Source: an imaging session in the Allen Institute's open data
# Strong patterns quiet most inhibitory cells in a running mouse's visual cortex

A stronger stimulus might be expected to recruit more inhibition. In the upper layers of this mouse's primary visual cortex, most of the imaged inhibitory neurons did the reverse. Of 538 cells, 85% were more active during a faint grating than during a bold one, and bold gratings pushed the typical cell below its activity in front of a blank screen. Only one cell in ten preferred the bold gratings.

The pattern of activity across these cells made a good gauge of contrast, and 51 minutes into the session the gauge jumped. Within about two seconds, with no change in the stimulus program or the animal's pace, the circuit began to treat gratings of 80% contrast as if they had about a quarter of that. It had only partly recovered when the recording ended, nearly twelve minutes later.

## The circuit and the experiment

Cortical inhibition comes from several families of neurons. Parvalbumin (PV) cells inhibit the cell bodies of excitatory neurons, and somatostatin (SST) cells inhibit their dendrites and most other interneurons. VIP cells mainly inhibit SST cells, and so can release excitatory neurons. Neurogliaform cells, common in layer 1, spread slow inhibition widely.

Earlier work found that VIP cells respond to faint gratings and SST cells to strong ones, with a changeover near 20% contrast (Millman and colleagues, eLife, 2020). That study imaged the families in separate mice. Here the calcium indicator jGCaMP8s was targeted to all inhibitory neurons, so the whole mixture could be watched together. Family identities are unknown, and every assignment below is a guess.

The mouse was a female of five and a half months, head-fixed on a running disc, with no task to perform. Eight planes, each 400 µm across, were imaged about 9.5 times a second at depths from 38 to 334 µm, from layer 1 to roughly the top of layer 4. She saw 1,092 drifting gratings in eight directions, each lasting two seconds and followed by a second of grey. One kind of block varied contrast from 5% to 80% at a drift rate of 1 Hz. The other held contrast at 80% and varied the rate from 1 to 15 Hz. Each 14-minute block ran twice, with six minutes of grey screen at the midpoint.

The logged grating times were 20 seconds early and have been aligned to the neural responses. The log only numbers each kind of grating, so contrasts, rates and directions are inferred from that order. No pupil or eye record was available.

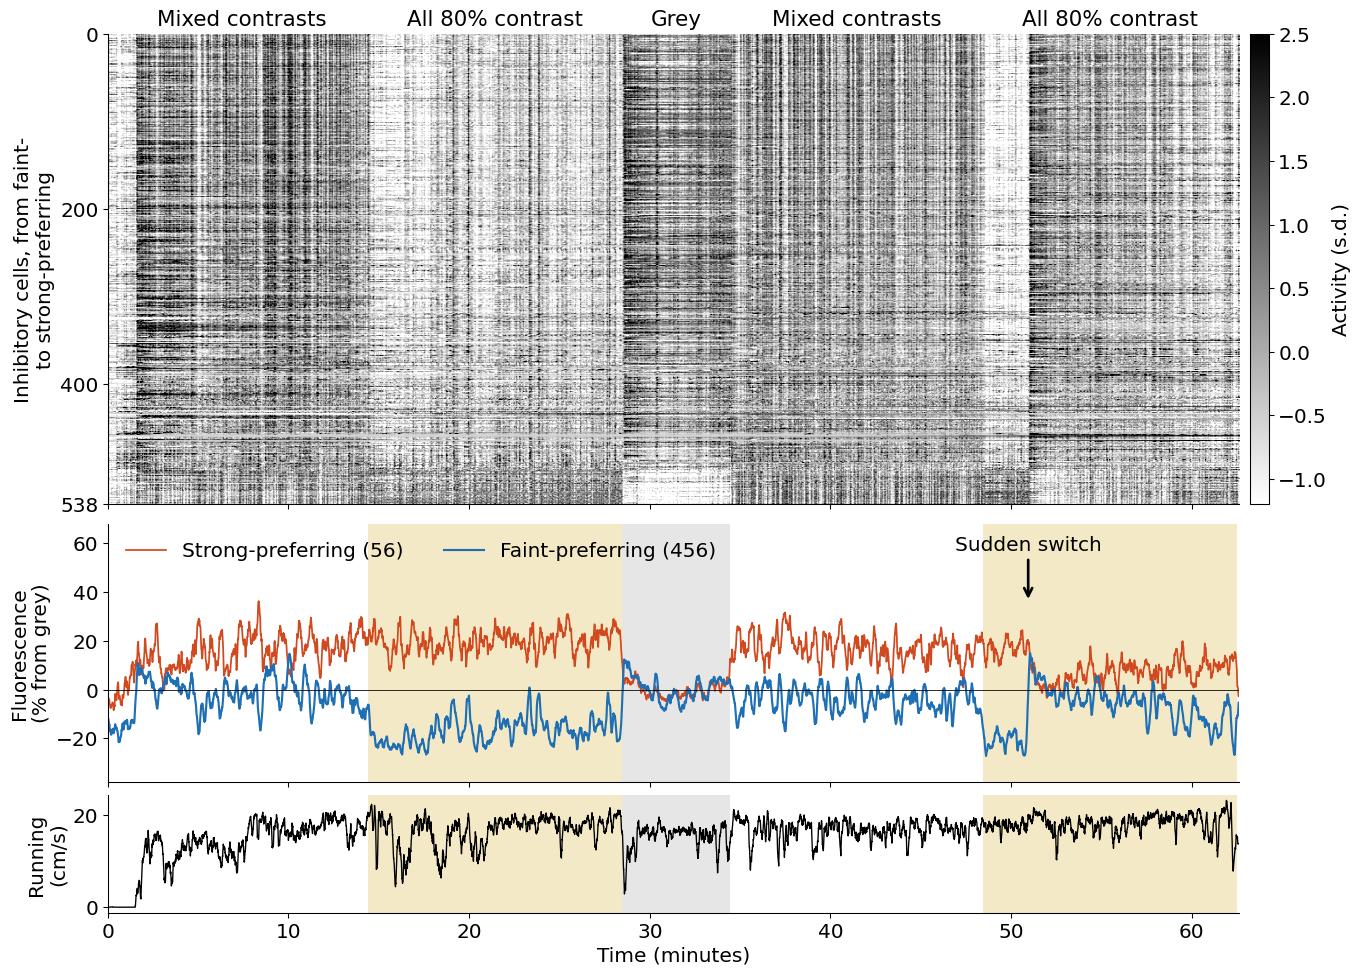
The figure shows the whole hour, with one row per cell. The mouse stood still for a minute and a half, then ran for 99% of the remaining time at a median of 17 cm/s. This is therefore cortex in an unusually steady, active state. Even so, most cells dim for minutes on end when every grating is strong, and brighten when the screen goes grey.

Unless stated otherwise, response sizes below give the median cell's fluorescence in the second half of a grating, relative to its level during the long grey screen.

## 1. Most inhibitory cells prefer faint gratings

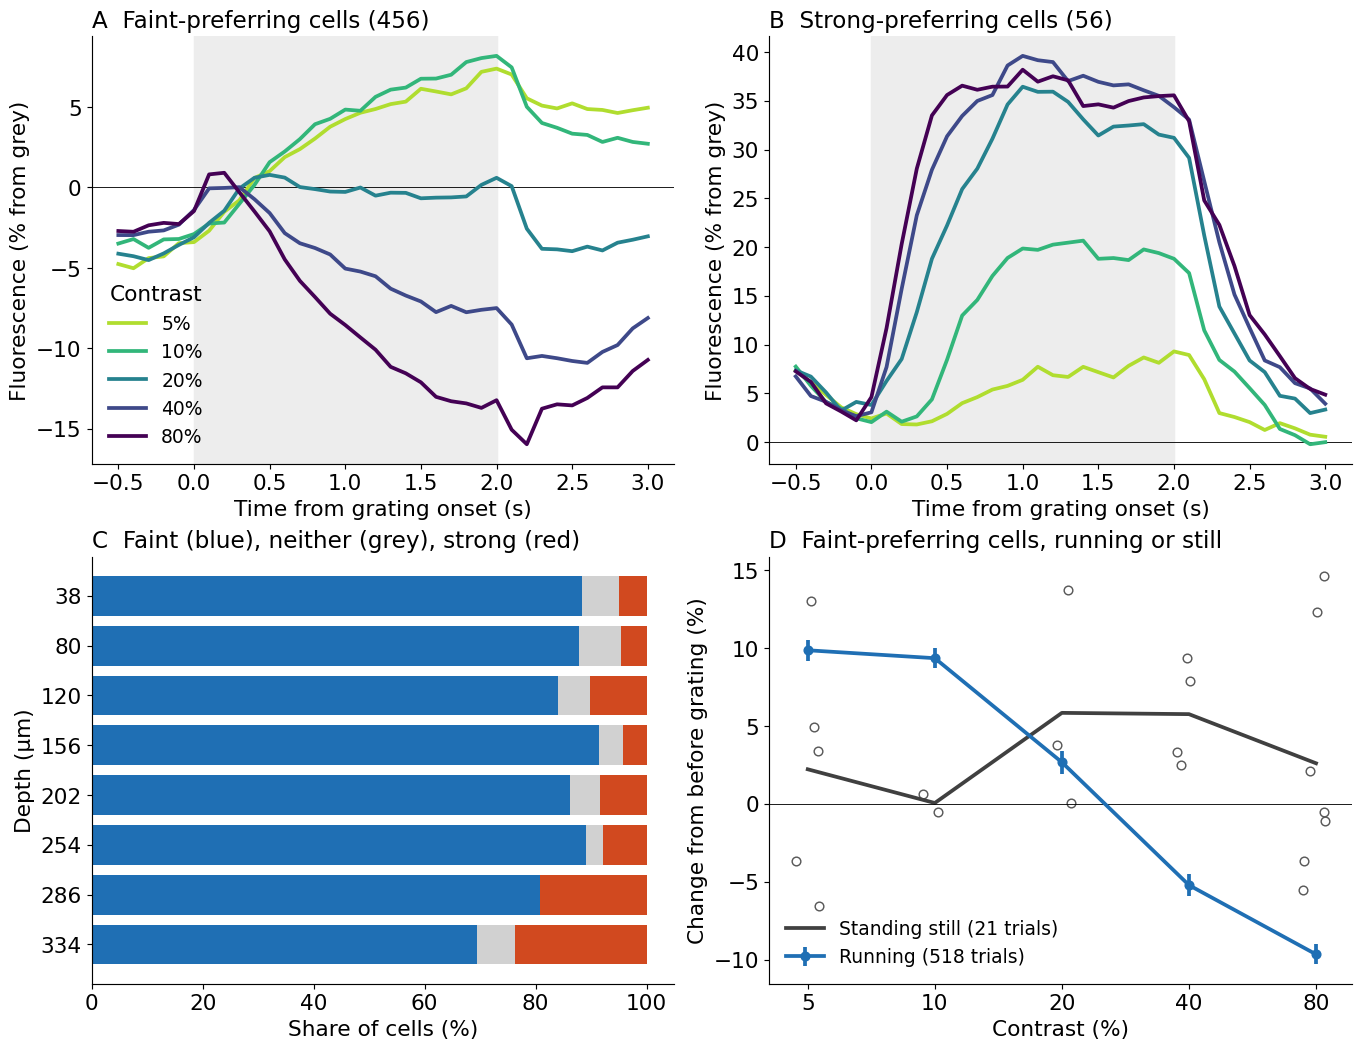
In all, 456 cells were significantly more active at 5–10% contrast than at 80%. These faint-preferring cells sat 6% above their grey level at the two lowest contrasts, level with it at 20%, and 12% below it at 80% (panel A). Both excitation and suppression contributed. Compared with a dozen blank trials, 211 of the 538 cells were excited at 10% contrast and 290 were suppressed at 80%.

The preference was stable. Of 443 cells that showed it in the first contrast block, 439 leaned the same way in the second, which began 20 minutes after the first ended. With trials shuffled, no cell qualified. Among trials of similar running speed, 449 still did.

The surrounding mesh of inhibitory fibres, the neuropil, also preferred faint gratings, and its light could inflate the count. Subtracting it in full left 394 cells. Measuring each cell as a ratio to its surroundings, which cancels dimming by blood along with any real shared signal, left 306. Even that harsh test leaves a majority overall, though only about four cells in ten in the two deepest planes.

VIP cells are a minority of interneurons, so unless labelling was very uneven they cannot account for this many cells. In the shallowest plane, in layer 1, 53 of 60 cells preferred faint gratings, in agreement with a 2024 preprint on layer 1 neurogliaform cells (PMC11247929). The same study found that neurogliaform cells in layers 2 and 3 prefer strong gratings during running, so they are poor candidates for the deeper cells. The majority may therefore include many PV cells. That would be surprising, because Bugeon and colleagues (Nature, 2022) found responsive PV cells to be almost always excited by gratings.

Their gratings were patches at most 60° wide, however, whereas these probably filled the screen. Theirs also lasted only half a second. Here a strong grating first gave the group a small lift, and fluorescence fell below its starting level only after about half a second. Much of the suppression would be invisible with brief stimuli.

## 2. A deeper minority responds quickly to strong gratings

Fifty-six cells preferred strong gratings. They rose 8%, 20% and 33% above grey at contrasts of 5%, 10% and 20%, then levelled off at 36–38% (panel B). They made up 21% of cells in the two deepest planes and 7% in the six above (panel C). Their contrast preference and depth make SST cells the best guess.

Contrast also set their timing. They reached half of their peak in 0.9 seconds at 5% contrast, 0.46 seconds at 20% and 0.20 seconds at 80%. They kept getting faster after their sustained response had stopped growing. Stronger input may simply drive the cells, or their calcium indicator, to a ceiling sooner, and some of the speeding may be inherited from earlier in the visual pathway.

The two groups also differed in how long a grating left its mark. The minority had nearly reset by the next one. In the majority's fluorescence, the previous grating's contrast still carried 47% as much weight as the current one, and the grating before that 19%. This carry-over disappeared once the signal's slow decay was allowed for, so it probably reflects lingering calcium rather than a memory in the cells' firing.

## 3. The preference for faint gratings appeared when running began

When the mouse set off, 497 of the 538 cells brightened. The faint-preferring cells gained 27% and the strong-preferring cells 11%.

During the 21 gratings shown while she stood still, the majority had no preference for low contrast (panel D). Gratings of 40–80% contrast raised their fluorescence by about 4% from the moment before, whereas during running the same gratings lowered it by 7%. Every stretch of 21 consecutive running trials in the contrast blocks showed the preference, including the first.

At rest the cells had less activity to lose, sitting about 17% below the grey level measured during running. On running trials that started almost as low, strong gratings barely lowered them further. Faint gratings still lifted them by 15–20%, however, against about 2% at rest.

Running is known to raise the activity of VIP and neurogliaform cells. A plausible reading is that it puts the circuit into an active state that faint input amplifies and strong input shuts down. But this rests on one short rest, which also coincided with the first gratings of the day. Running, arousal and novelty cannot be separated here.

## 4. A simple seesaw does not explain all of the suppression

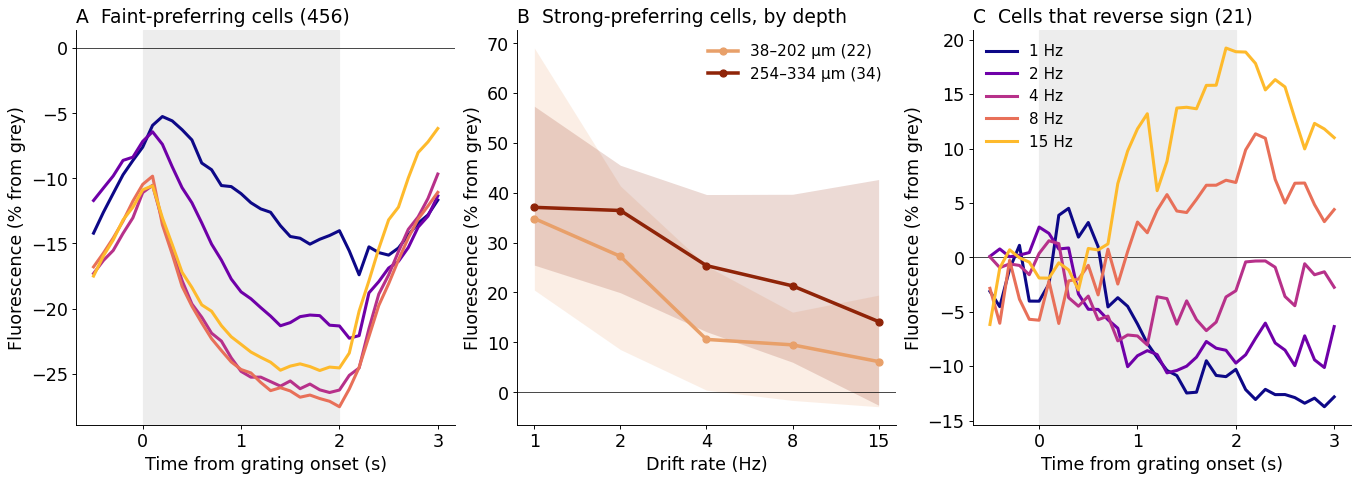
The obvious mechanism is a seesaw, in which strong gratings drive SST cells and these inhibit everyone else. Across the contrast trials the two groups did move in opposition, with a correlation of −0.54.

Yet faster gratings deepened the suppression while weakening the supposed suppressors. From 1 to 8 Hz, the majority sank from 13% to 26% below grey (panel A, colours as in panel C), and the strong-preferring cells fell from 36% to 14% above it. Likewise, doubling contrast from 40% to 80% deepened suppression without raising the minority's sustained response.

The groups' own fluctuations do not settle the matter, because the answer depends on how much neuropil light is removed. Across repeats of an identical grating, the two groups were nearly uncorrelated, at about −0.1. With the neuropil subtracted in full they were opposed, at about −0.4, as a seesaw predicts. On the grey screen they rose and fell together, with a correlation of 0.50. That fell to 0.04 with full subtraction, and to about −0.3 with each cell measured as a ratio to its surroundings.

Activity without a stimulus did preserve some of the circuit's organisation. Pairs of cells within a group were twice as correlated as pairs across groups, 0.21 against 0.11. Pairs that fluctuated together on the grey screen also tended to share their trial-to-trial fluctuations during gratings, with a correlation of 0.60 between the two patterns. Shared inputs seem to persist with or without a stimulus.

One explanation for the extra suppression is that strong gratings withdraw excitation from the majority. Mouse cortex is known to behave as an inhibition-stabilised network, in which inhibitory cells depend so heavily on local excitation that the two populations can fall together (Sanzeni and colleagues, eLife, 2020). Millman and colleagues also found that excitatory cells in layers 2 and 3, as a population, respond more to faint gratings than to strong ones. Excitatory cells were not recorded here, so this remains a hypothesis.

Alternatively, the important suppressors may lie deeper. Among strong-preferring cells clearly driven at 1 Hz, 13 of 33 in the three deepest planes kept more than half their rise from the pre-grating level at 8 Hz, against 2 of 20 above. The two depth groups overlap widely (panel B), so this is only a hint.

## 5. A few cells break the rules

About twenty faint-preferring cells reversed their response as gratings sped up (panel C). At the same 80% contrast, they sat 10% below grey at 1 Hz and 13% above it at 15 Hz, a rate that held their group as a whole 24% below. Their calcium kept climbing until the grating ended. They were scattered over seven of the eight planes, and preferences for fast gratings found in half of the trials held in the other half.

For most of these cells, a very fast grating might simply act as a faint one. Only about five rose clearly further for it than for faint gratings. Those few may receive a separate input tuned to rapid change, or be released as the slow-preferring cells of the minority drop out.

One cell at 80 µm opposed the population in a different way. It was about 70% above its baseline while the mouse stood watching gratings, and only 6% above it during the hour of running. It also responded to the disappearance of strong, slow gratings, peaking 0.6 seconds after they ended. That looks like a rebound from inhibition. Other cells that favour rest could easily have gone undetected in a mouse that hardly stopped.

## 6. Suppressed cells still carry the direction of motion

Contrast mattered more than direction to individual cells. Slow drift aside, it explained 26% of the variation in a typical faint-preferring cell's response, and direction added 9%. These modest preferences were nonetheless consistent, with a median correlation of 0.78 between a cell's direction tuning in the two contrast blocks.

Together, the cells identified which of eight directions was shown on 91% of held-out trials, where chance is 12.5%. They reached 73% even at 5% contrast. The faint-preferring cells alone scored 88% at 80% contrast, while most of them were being suppressed. Running speed predicted direction no better than chance, and removing the neuropil's contribution left overall accuracy at 89%. Each cell probably inherits a small bias from the excitatory neurons that happen to feed it.

At low contrasts the majority favoured horizontal motion and one adjacent oblique direction. Millman and colleagues found that VIP cells strongly favour front-to-back motion, the direction that running produces. This broader population responded about equally to the two horizontal directions. The compass labels here are inferred, so the comparison is tentative.

## 7. At minute 51, the cells began to treat strong gratings as faint

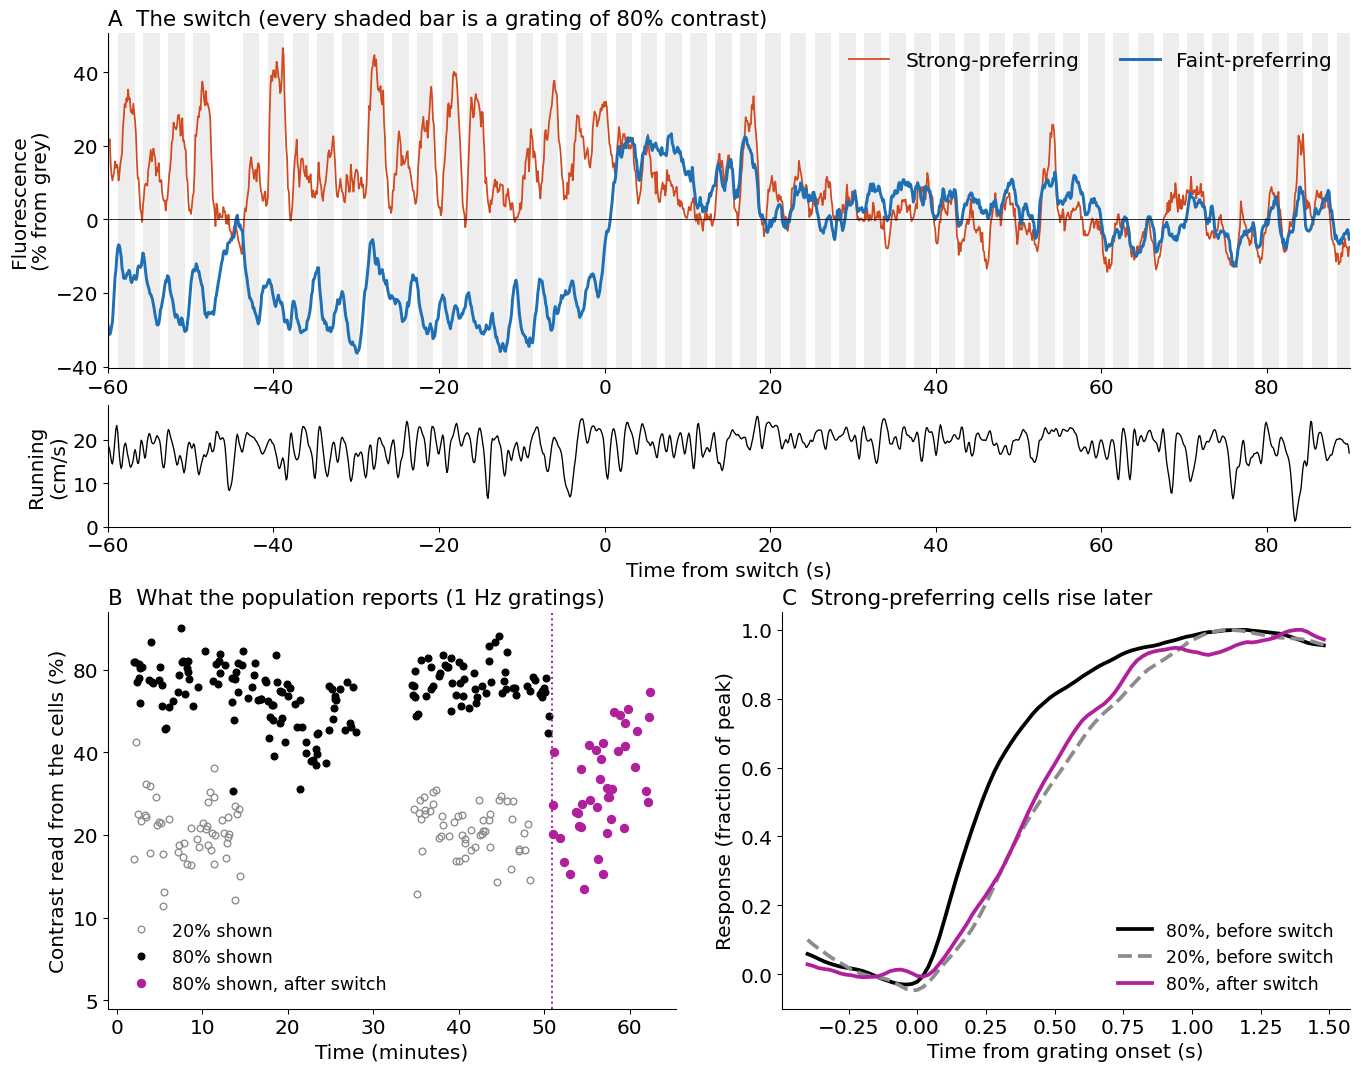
Two and a half minutes into the final block, the suppression abruptly lifted (panel A). Comparing the two and a half minutes on either side, 432 of the 456 faint-preferring cells brightened, and the group's median change was 30%. Meanwhile 43 of the 56 strong-preferring cells dimmed. The majority's step was as large as the one at the start of running, yet speed barely changed, from 17.5 to 18.2 cm/s.

A microscope fault is unlikely. Intermingled cells moved in opposite directions according to their visual preferences, and the focus, which crept about 8 µm over the hour, made no jump. Nor had the gratings stopped. The cells still identified the direction of 40 of the 41 slow gratings that followed.

What changed was the apparent strength of the stimulus. A readout of contrast from all the individual cells, calibrated on the mixed blocks, named the correct one of five levels on 88% of held-out trials. It read the ten slow 80% gratings just before the switch as 67%. For the next five and a half minutes it read such gratings as 24%, and after that as 35% (panel B). It had also sagged during the earlier all-strong block, to about 40% for a few minutes, perhaps through adaptation. That decline was gradual, however, and left the minority's timing almost unchanged.

The switch did change their timing. Before it, the strong-preferring cells reached half of their peak in 0.24 seconds, or 0.3 seconds over the last ten slow gratings. In the minutes after it they took 0.44 seconds, and their rise, scaled to its peak, lay almost exactly on their earlier response to a true 20% grating (panel C). Size and timing thus agree that an 80% grating now acted like one of 20–25%.

The cause was not recorded. My best guess is that something degraded the image at the eye, such as a film of secretion or a partly closed lid, and then slowly cleared. Across cells, the change resembled the one caused by replacing gratings with a grey screen (correlation 0.74) far more than the one caused by starting to run (0.24).

An internal change remains possible, and there are hints of arousal. Both groups were active together for the first several seconds, and 47 cells reached their peak for the whole session within 20 seconds, about as many as when running began. One normally quiet layer 1 cell produced its largest burst of the hour, doubling in brightness. An irritated eye could cause both arousal and a blur. A surge of arousal that weakened visual input, or an unlogged change in the display, cannot be excluded.

## What this session suggests

In this one running mouse, rising contrast changed which inhibitory cells were active. Faint patterns favoured a large population spread through the upper layers. Strong patterns quieted it and engaged a small, faster, deeper one, with the changeover near 20% contrast. That is the changeover known for VIP and SST cells, but here it involved most of the imaged inhibitory population.

The switch at minute 51 shows how quickly this balance can tip. One unplanned event, which left running unchanged and direction readable, moved most of the local inhibitory cells into their low-contrast state for minutes.

